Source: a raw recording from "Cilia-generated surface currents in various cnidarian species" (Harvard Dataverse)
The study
The authors filmed live cnidarians of many groups (corals, anemones, corallimorpharians, zoanthids, octocorals, hydrozoans, scyphozoans, cubozoans and a staurozoan) after adding fluorescent beads, to trace any water movement along the body surface and examine the possible role of cilia. There are usually three specimens or colonies per species, with no recorded treatments or controls.

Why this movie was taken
It is one recording of this survey, Sinularia sp. colony #1, a soft octocoral with eight-tentacled polyps. A concentrated suspension of 63-75 µm beads was applied; when is not recorded. Single view, magnified colour-camera video under red fluorescence lighting. Beads are bright dots or clumps, and discs when out of focus; tissue tint depends on lighting. Neither cilia nor tissue is recorded as labelled. Orientation and scale are unknown; glow enlarges beads. The excerpt has 300 frames, 0.1668 s apart, from 52.0 to 101.9 s of a 133 s video, one frame in five kept, chosen for a steady view. Beads can also move by sinking, leftover flow or the animal's own movements, and can stick in mucus; whole-view shifts and focus changes can come from the operator.

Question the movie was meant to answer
Do beads on or near the colony move relative to its surface, and if so where, in what direction and in what manner?

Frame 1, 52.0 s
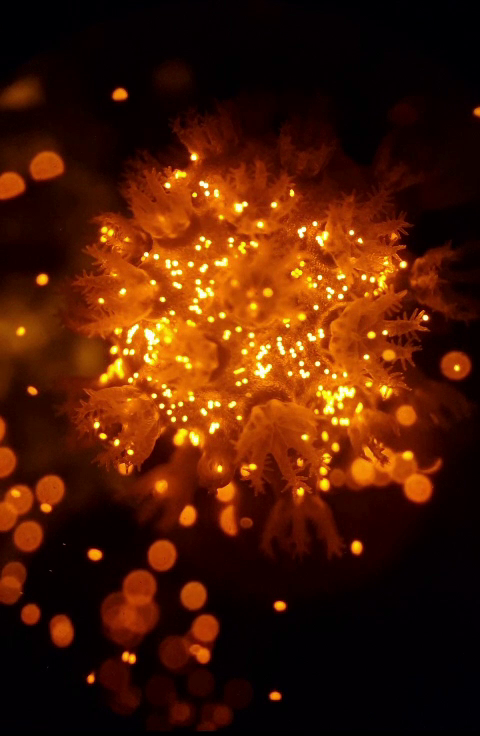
This Sinularia colony is a community of small polyps set in a shared fleshy tissue, the coenenchyme. In octocorals generally, the coenenchyme is stiffened by calcareous sclerites and threaded with canals that link the polyps' gut cavities. Each polyp bears eight tentacles fringed with pinnules, which widen the surface for catching particles and exchanging gas, around a mouth leading to a pharynx with a ciliated groove, the siphonoglyph, that drives water inward. Cilia on outer epithelia can also move water and mucus in many cnidarians. Whether they do so on this colony's surface is what the beads test. At 63-75 µm they are large and prone to settling, so only sustained travel relative to the tissue, in a consistent direction, would suggest surface transport.

The colony is now open and apparently undisturbed: many polyps around its margin are extended, with tentacles spread and pinnules resolved, while some central ones show less of their crowns, either because they face the viewer or are partly closed. Beads lie mainly on the coenenchyme between polyps, singly and in dense clumps, with fewer on tentacles. They probably settled there and may be held by mucus. Blurred beads beyond the colony lie at other depths. One frame cannot reveal flow.

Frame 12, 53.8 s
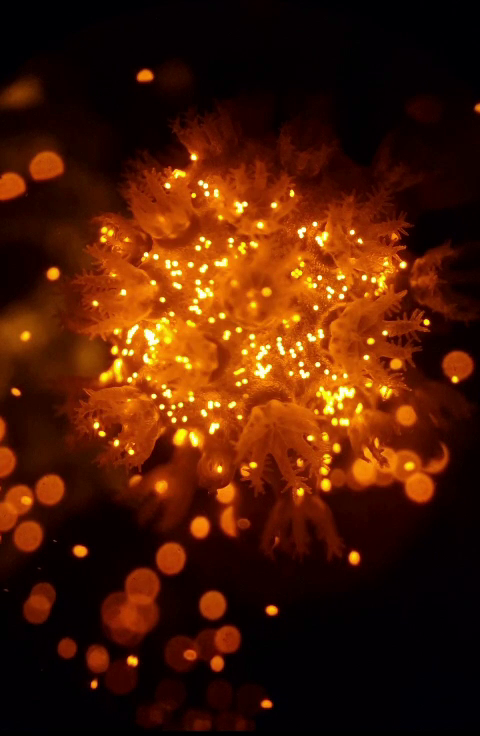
The colony's coenenchyme beads stay put while the water around it moves. Bead clumps keep their positions between polyps, so any ciliary beating there is not visibly shifting these beads over 1.8 s, perhaps because mucus or their own weight holds them. The polyps remain extended with no contraction, so the drift cannot be explained by tentacle strokes or withdrawal. One bead on the left-hand polyp behaves differently: it slides about a bead width outward along a tentacle toward the tip. Ciliary or mucus transport, or gravity on a sloping tentacle, could move it.

Free beads travel smoothly, but not all the same way. Sharper ones below the colony mostly drift left, and one beyond its upper edge moves up and right, while several blurred beads at lower left move down and right, some alongside discs that stay still, probably resting on something. One drifting bead near the lower left polyp slips out of view behind it, placing it deeper than the crown. Opposing paths suggest layered or recirculating water, probably leftover flow, though a colony-driven contribution is not excluded.

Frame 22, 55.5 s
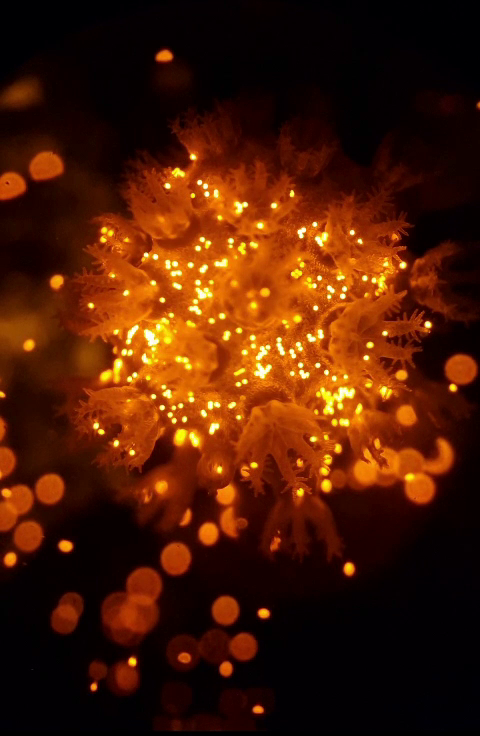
The colony still shows no visible transport along its coenenchyme: the bead clumps between polyps keep their places while the surrounding water carries free beads past. Crowns also stay open, so neither tentacle strokes nor withdrawal is powering this drift. The stationary beads may be stuck in mucus or too heavy to be moved, so they do not rule out ciliary beating beneath.

The lower-left polyp now shows water passing behind it. A bead appears as fragments between its tentacles, probably the one that slipped behind earlier, and another emerges on the opposite side, down and to the right, in step with nearby blurred beads. The tentacles therefore do not block this deeper stream, and neither bead is seen being captured.

Nearer the left edge, two sharper beads travel in opposite directions, one left and one right and down. That crossing supports sheared or recirculating water rather than a single whole-view shift or simple sinking, but its source remains unresolved.

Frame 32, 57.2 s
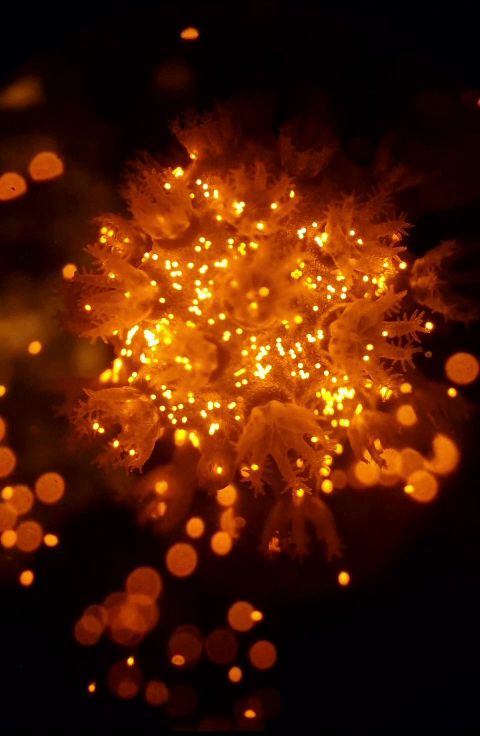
The colony still holds its beads in place while water moves around and behind it. The clumps on the coenenchyme keep their spacing, and the polyps stay extended without strokes or withdrawal, so any ciliary beating at the surface is not visibly transporting these beads.

The blurred, deeper polyp at the lower left shows the clearest passage. The bead seen in pieces between its tentacles is hidden, then reappears farther down and to the right, while the bead that was emerging is now fully clear and continues the same way. The tentacles screen both from view without visibly deflecting or catching them.

On the colony's left side, another bead drifts up and right toward a polyp's tentacle tips at a steady pace. This could look like feeding flow, but the bead above the colony also moves up and right, away from it, and the sharper ones below still go left. The pattern fits water circulating past the colony better than inflow to mouths, though its driver remains unknown.

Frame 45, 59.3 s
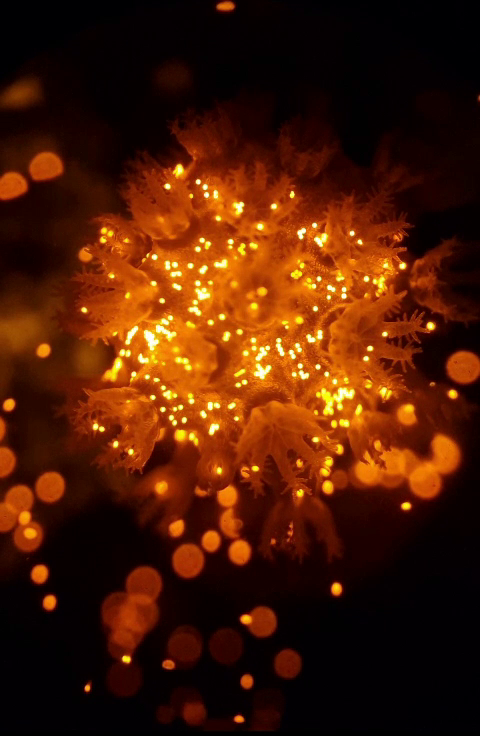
The water keeps circulating past a passive colony, and the new evidence is how cleanly it divides by depth. Below the colony, a sharp bead moving left passes across a blurred disc moving right and down. At the left, another leftward sharp bead crosses paths with a larger, right- and downward-moving one. Settling or a whole-view shift cannot produce opposite headings side by side, so sheared or recirculating flow remains the best reading.

Behind the deeper lower-left polyp, the fragmented bead disappears, then emerges whole beyond the tentacle tips on the same down-and-right course as its neighbours. The crown therefore hid this bead without retaining it.

The bead approaching the left-hand polyp reaches its tentacle tips and dims, possibly passing behind them. It keeps a steady pace, giving no sign of being drawn toward a mouth, and capture is not seen. On the same polyp, the bead lying along a tentacle keeps sliding toward the tip, nearly three bead widths from where it began, so particles can move along this animal's surface away from a mouth; cilia, mucus or gravity could do it. Polyps stay extended and most coenenchyme beads stay put.

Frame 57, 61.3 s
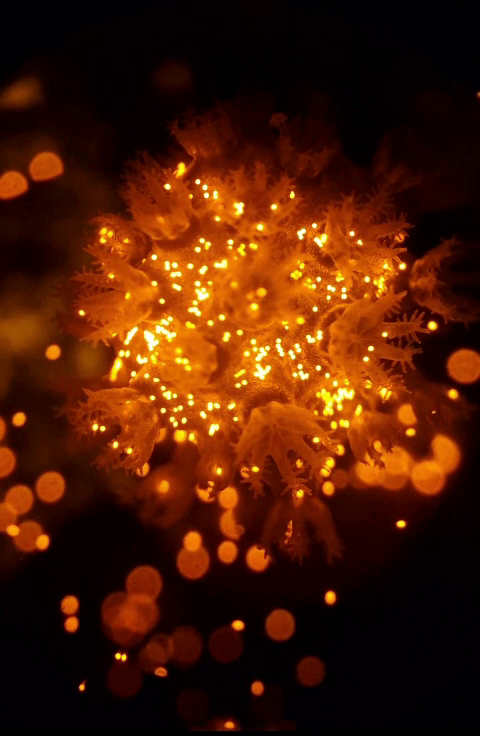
The colony stays passive as water slides past and beneath it. Crowns remain open and most coenenchyme clumps keep their spacing, but some beads low on the colony, between the lower-left and lowest crowns, edge toward its margin by a fraction of a bead width. The bead on the left-hand polyp also slides farther out along its tentacle.

The new detail is a gradient in speed. Two blurred beads at lower left both travel right and down, but the upper covers more ground and closes on the lower. Sinking alone would not produce their sideways travel, so sheared flow is the better explanation, although bead size and depth could contribute. Sharper beads farther below still drift left or down-left.

The tentacles again act as screens. One bead emerges from behind the sharp lower-left crown, and another becomes partly covered by the lowest polyp's tentacle tips without visible deflection. The bead at the left-hand polyp's tips has disappeared, probably behind the crown, though capture cannot be excluded. A dim spot appearing above the upper polyps may be an emerging bead or a tentacle tip. No bead is visibly drawn to a mouth, so the flow's driver remains unresolved.

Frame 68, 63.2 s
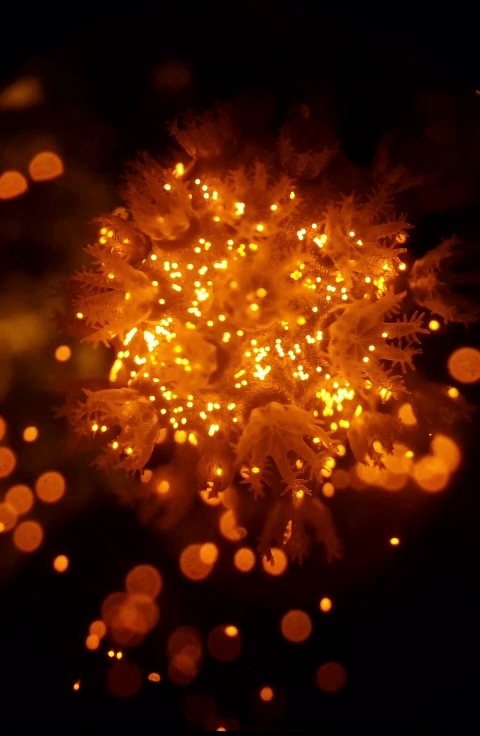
The colony remains passive in circulating water: most coenenchyme clumps keep their spacing and its crowns stay open. The beads low on the colony keep edging toward its margin, and the one on the left-hand polyp creeps toward its tentacle tip, so slow surface movement continues in places.

The faint spot above the upper polyps has moved right and slightly upward while dimming, so it is probably a drifting bead, not a tentacle tip. It leaves the colony, as the earlier upper bead did. Another small spot has appeared beside an upper-left crown, beyond the polyp where a bead disappeared. If it is that bead, water carried it behind the crown rather than into a mouth, but the link is unproven.

Below the colony, the paired beads continue right and down, with the faster, upper one drawing alongside the other, while nearby sharper beads go left. Discs at the left edge stay still, arguing against a whole-view shift. One bead slides farther behind the lowest polyp's tentacles without visible capture. Sheared flow plus some sinking fits these paths; its driver remains unresolved.

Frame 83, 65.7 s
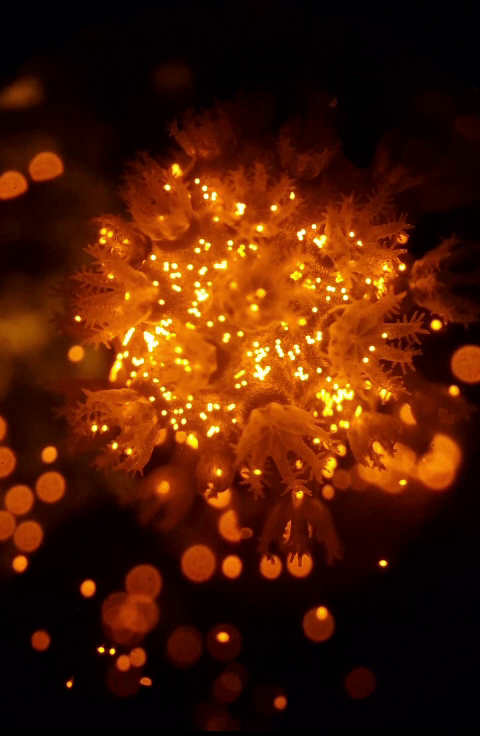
The colony stays passive while water slides beneath it in layers. Its crowns stay open and most coenenchyme clumps hold their spacing, though beads low on the colony still creep toward its margin, about a quarter of a bead width at most.

The clearest evidence is now a crossing. The two blurred beads travelling right and down pass across a sharp pair drifting slowly left and slightly up, and the formerly trailing one has overtaken its partner. That slow rise means sinking is not governing the sharp pair, while large blurred discs nearby stay still, probably resting on something. Sheared flow remains the best reading.

At the lowest polyp, the bead screened by tentacles has moved right behind their tips, still broken into pieces by them, with another following; neither is visibly captured or deflected. The spot beside the upper-left crown edges along it and vanishes, more likely hidden than eaten. A faint spot appears beyond the upper polyps, but whether it is the earlier one is unclear. None of this ties the flow to polyp activity, and leftover circulation could suffice.

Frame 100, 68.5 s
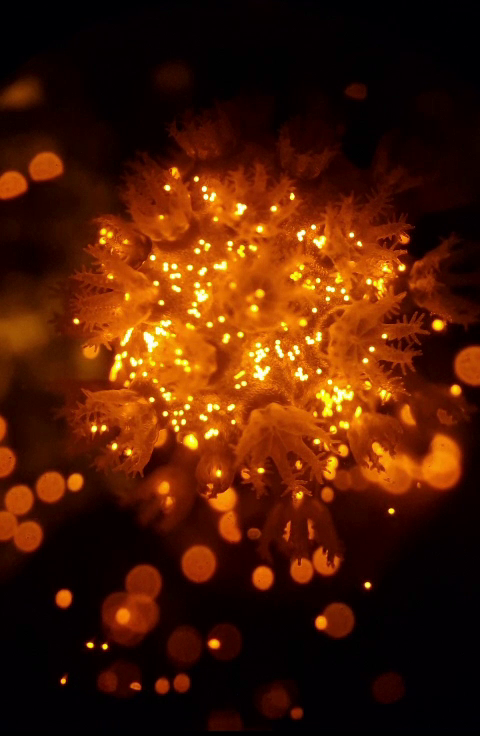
The colony stays passive while deeper water sweeps beneath it along what now looks like a curved route. Blurred beads left of and below it move right and down, three at the lowest polyp's tentacle tips move mainly right with the leading one rising slightly, and the spot beyond the upper polyps, now clearly a drifting bead, continues right and up. Sinking cannot produce that change of heading, so the deeper stream may circulate past the colony. Sharper beads below the right side instead fall left, and the sharp pair still creeps left and up, so the layers remain opposed.

Water also passes behind the crowns: one bead moving right becomes partly hidden at the colony's left margin, and another appears in fragments through the blurred lower-left polyp. Neither is visibly captured.

On the surface itself, the bead on the left-hand polyp has nearly reached its tentacle tip, about four bead widths from its start and slowing. Some coenenchyme beads low on the colony creep toward its margin, while most hold their spacing. Crowns stay open. The steady drift gives no sign of a tentacle-driven pulse, but leftover flow and continuous ciliary driving cannot be separated here.

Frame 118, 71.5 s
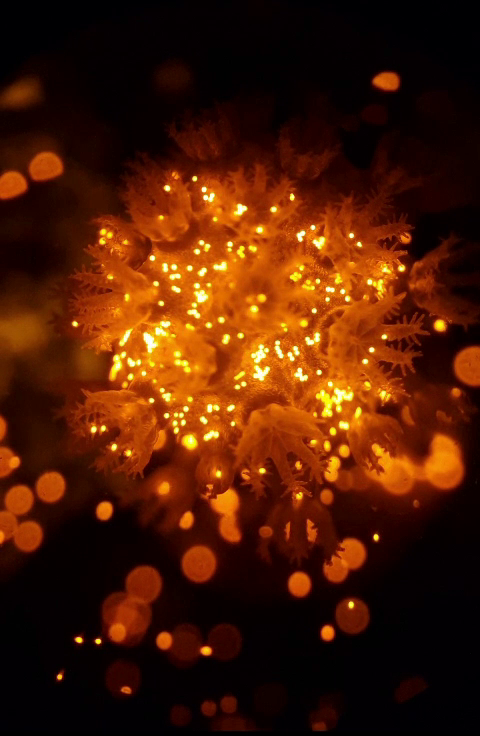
A polyp low on the colony makes a fast, local movement: between 68.5 and 69.0 s one of its tentacles folds inward, uncovering a bead behind its tip and dimming one beside it, then starts to extend again. Muscle on the tentacle's oral side would probably produce this, and nearby beads could have triggered it, but capture is not seen. Its other tentacles and the neighbouring crowns stay open.

Water keeps flowing behind and beneath the colony, and the curved route suggested earlier is better supported. Of the three blurred beads at the lowest polyp, the trailing one moves right and sinks slightly, the middle runs almost level and the leader rises, while beads farther left still descend steeply. The turn thus seems to depend on position, as in a stream curving around the colony's lower side.

The bead seen in fragments through the blurred lower-left polyp vanishes, then one emerges beyond its far edge on the same course, almost certainly the same bead. The opposing layer persists: the sharp pair creeps left and up, its leader pulling ahead, while sharp beads below the right side fall left. Some coenenchyme beads creep toward the lower margin; most hold. The steady stream fits either leftover circulation or continuous ciliary driving.

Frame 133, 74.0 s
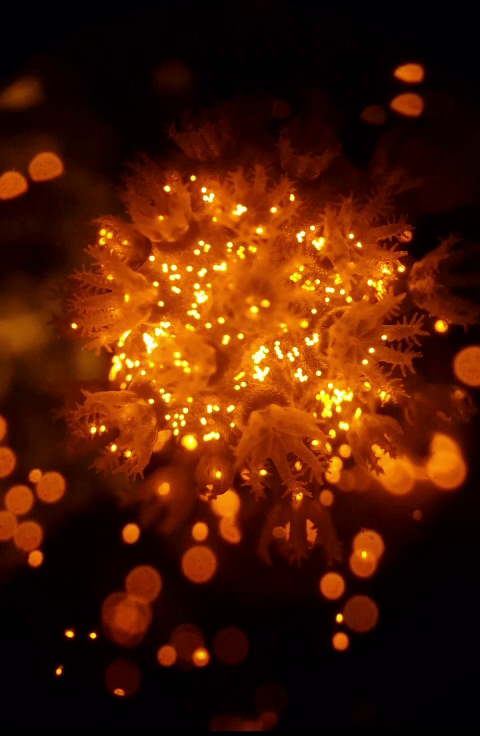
The deeper stream keeps curving under the colony, and individual beads can now be seen making the turn. Of the three blurred beads near the lowest polyp, the trailing one has levelled out, while the middle one, almost level earlier, now climbs slightly behind the leader. Beads farther left still move right and down. The change of heading thus recurs along one route, supporting circulation that bends around the colony's lower side.

Above the upper right polyps, a second bead brightens and follows the first up and right, with a fainter third behind, so this outward path is a recurring stream rather than one wandering bead.

The opposing layer persists: the sharp pair creeps left and up, while sharp beads below the right side still move left and down. A dim disc is passing across the lowest crown, probably in front of it, without visible capture. Most crowns stay open, and the tentacle that folded extends a little further. Most coenenchyme clumps hold their spacing, but beads on the lower left slide toward the margin by up to a quarter of a bead width, so slow surface movement continues. The flow's driver is unresolved.

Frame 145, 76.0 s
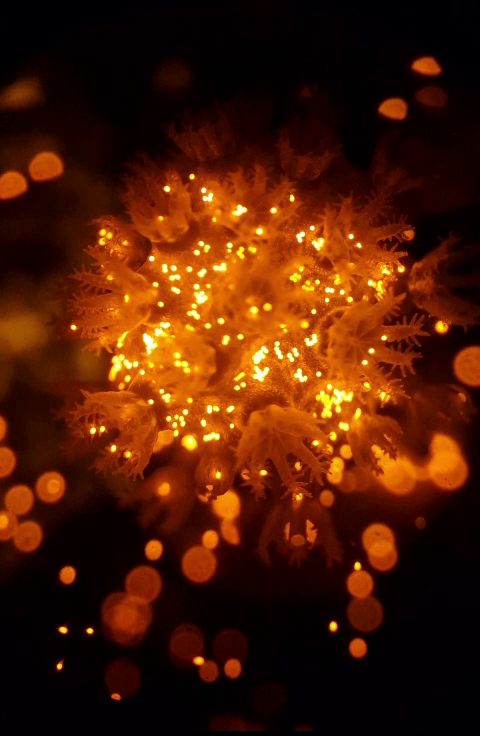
The stream beneath the colony appears to slow as it turns. The three blurred beads beyond the lowest polyp are bunching: the trailing one travels farthest, almost level and barely rising, the middle one less, and the leader least while climbing. Water may slow on the rising side of a circulation, or turn toward or away from the viewer, which would shorten its apparent path.

The dim disc at the lowest crown shows whole across its central tentacle, so it passes in front. It keeps moving right and slightly down, uncaptured.

Above the colony, three beads travel right and up as one fades and another brightens, with a fourth faint one following from above the upper crowns, so the outward stream persists. Below, discs heading right and down cross a sharp bead that moves mainly down, and the sharp pair still creeps left and up. Crowns are open. Most coenenchyme clumps stay put, while beads on the lower left keep edging toward the colony's margin, too slowly to say whether weight, mucus or cilia moves them.

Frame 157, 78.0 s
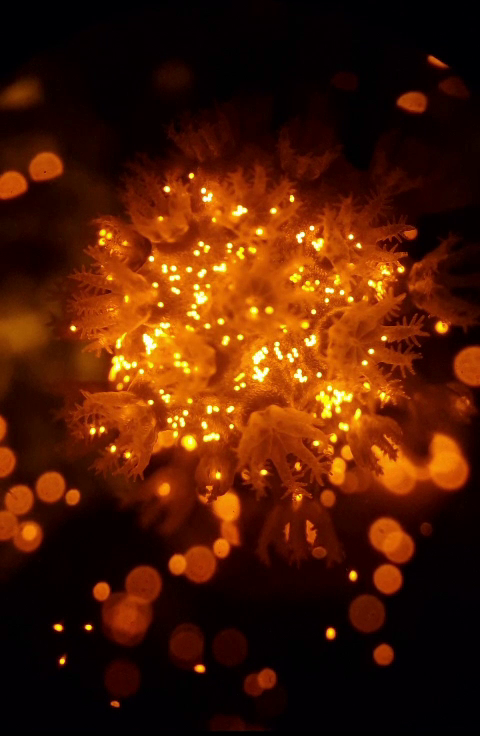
The water beneath the colony appears to move more slowly close to its underside. Of the blurred beads heading right and down, the one nearest the crowns advances least, those farther out travel roughly two to three times as far, and the fastest, well below, is catching its partner. That would fit tissue dragging on water driven from elsewhere, whereas flow pushed by surface cilia would more likely be fastest near the tissue. Unknown bead depths keep this tentative.

The bunching at the turn persists: the trailing bead still goes farthest, the leader least. The disc at the lowest crown stays whole as it moves right and down over the tentacles, supporting passage in front, without capture. Above, the outward stream continues, while the sharp pair creeps left and up and other sharp beads move mainly down. Crowns stay open. Most coenenchyme clumps hold their spacing, but on the lower left some beads slide toward the margin by up to a third of a bead width.

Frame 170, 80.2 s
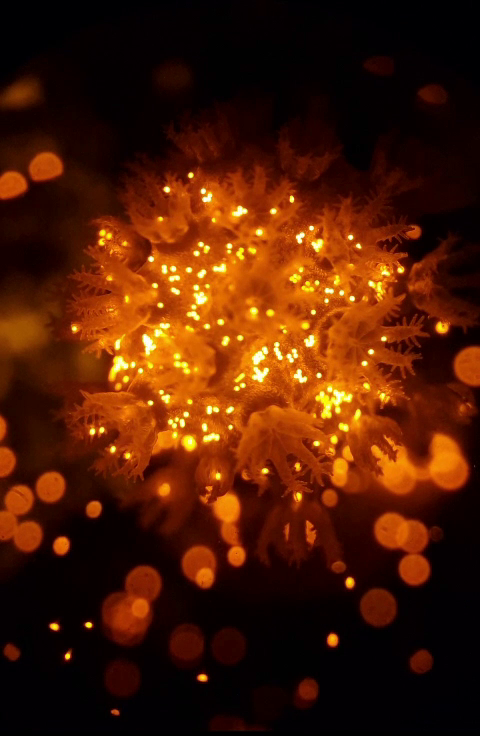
The water speeds up with distance from the colony, and the pattern now appears on both sides of the turn. Among beads heading right and down, the one nearest the crowns again travels least, and those farther out move about two to three times as far. The outermost pair now nearly coincides. Beyond the lowest polyp, upward-turning beads nearest the crowns barely advance, while outer ones cover more ground and one passes the former leader. The earlier bunching may thus partly reflect slower water beside the colony, rather than only slowing along the turn. Tissue drag on an external circulation remains a likely explanation, though depths are unknown.

The bead crossing the lowest crown has now cleared its tentacle tips, so that polyp did not catch it. Above, the outward stream continues as some beads leave view. Sharp beads below mainly move down or creep in different directions. Crowns stay open.

On the coenenchyme most clumps hold, but beads on the lower left slide toward the margin by over a third of a bead width at most and pack together, so they are not fixed to the tissue. Their weight could draw them downslope; mucus or cilia could also carry them.

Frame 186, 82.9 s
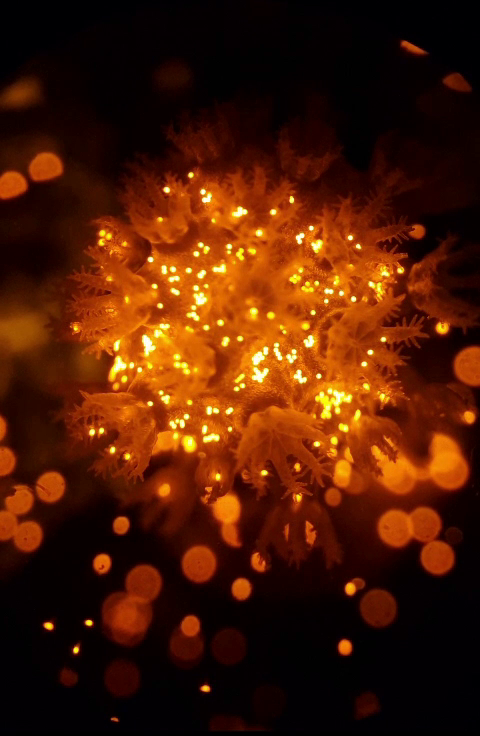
The colony continues to border a stream that runs faster farther out, and the rise now looks graded. Of the deeper beads heading right and down, the one nearest the lower-left crown advances least, the next somewhat more, and the farthest about twice as far. That fits tissue drag on water moved from elsewhere better than cilia pushing fastest at the surface, though bead depths remain unknown. On the rising side, the outermost bead again climbs farthest while inner ones lag.

One bead slides behind the lowest polyp's tentacle tips, which cut its outline without deflecting or visibly catching it.

The opposing layer is losing its common direction. The sharp pair's leader keeps moving left and its follower nearly stalls, while a third below them moves right and up. A weak local eddy, or beads passing between the opposed layers, could do this; sinking alone could not. Crowns stay open. Most coenenchyme clumps hold their spacing, but beads on the lower left keep creeping down toward the margin and those on the left edge outward, so slow movement along the surface continues in places.

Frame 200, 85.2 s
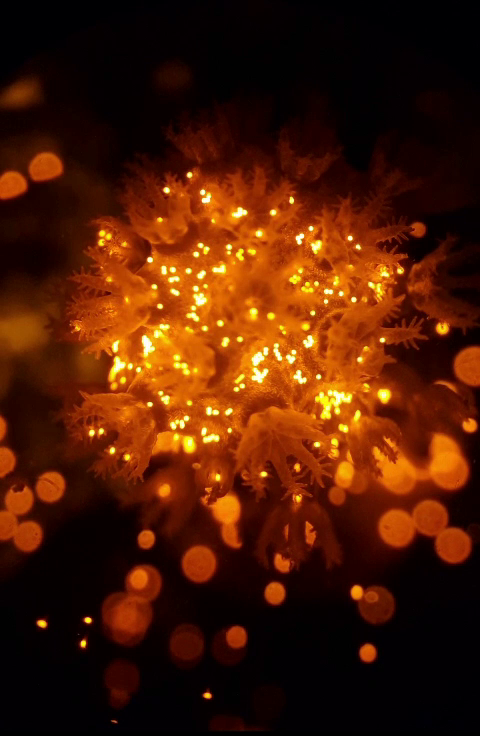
The right-hand polyp now acts: two neighbouring tentacles fold inward one after the other, the first clear bout of activity in this crown. The first, spread with its pinnules out, rolls up within about 0.3 s near 83 s and stays as a smooth, rounded lobe close to two beads resting at the tentacle bases. About 1.8 s later the next tentacle snaps inward within a frame or two (84.9-85.0 s), uncovering a bright bead behind it. Contraction of oral-side muscle probably drives this. Bead contact may have triggered a feeding or cleaning response, but spontaneous folding is possible. Its other visible tentacles and the neighbouring crowns stay open, so the response is local.

The deeper stream shows no matching surge, so the folds do not drive it. Beads moving right and down farther from the crowns cover roughly twice the distance of those nearest, still favouring tissue drag on water driven from elsewhere. The bead behind the lowest polyp shows almost whole in a gap, then is cut by the next tentacle, without capture. Above, the last two outward-moving beads leave view without a visible successor. Most coenenchyme beads hold, while some on the lower left creep toward the margin.

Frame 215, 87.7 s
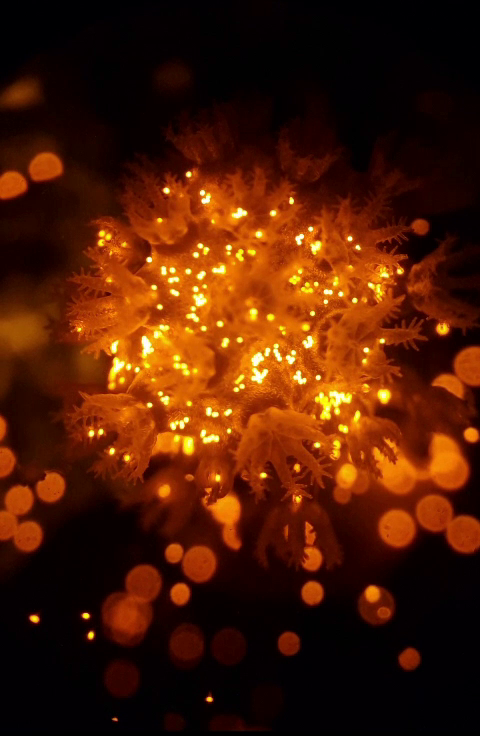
The right-hand polyp keeps its first folded tentacle rolled up beside the two beads at its oral side, while the second unfolds and spreads its pinnules again by the end of the interval. So one tentacle relaxes within about two seconds while its neighbour stays bent, as expected if each is controlled separately. Neither bead is seen entering the mouth.

The deeper water keeps shearing past the colony. Under the lowest polyp, a bead starting slightly behind the one screened by the tentacles draws level beneath it, so water farther out moves faster at nearly the same point along the stream. Other beads travelling right cover more ground with distance from the crowns, the dim outermost one about twice as far as the innermost. This again favours tissue drag on external or leftover flow, with depth unknown. The screened bead passes to the next gap between tentacles, nearly whole and uncaptured.

At the lower right, a disc rises from behind a dim crown as a smaller bead descends; both are drifting beads, since the crown keeps its place. The three sharp beads at lower left all rise but diverge sideways. On the coenenchyme, slow outward creep continues at the left and lower left.

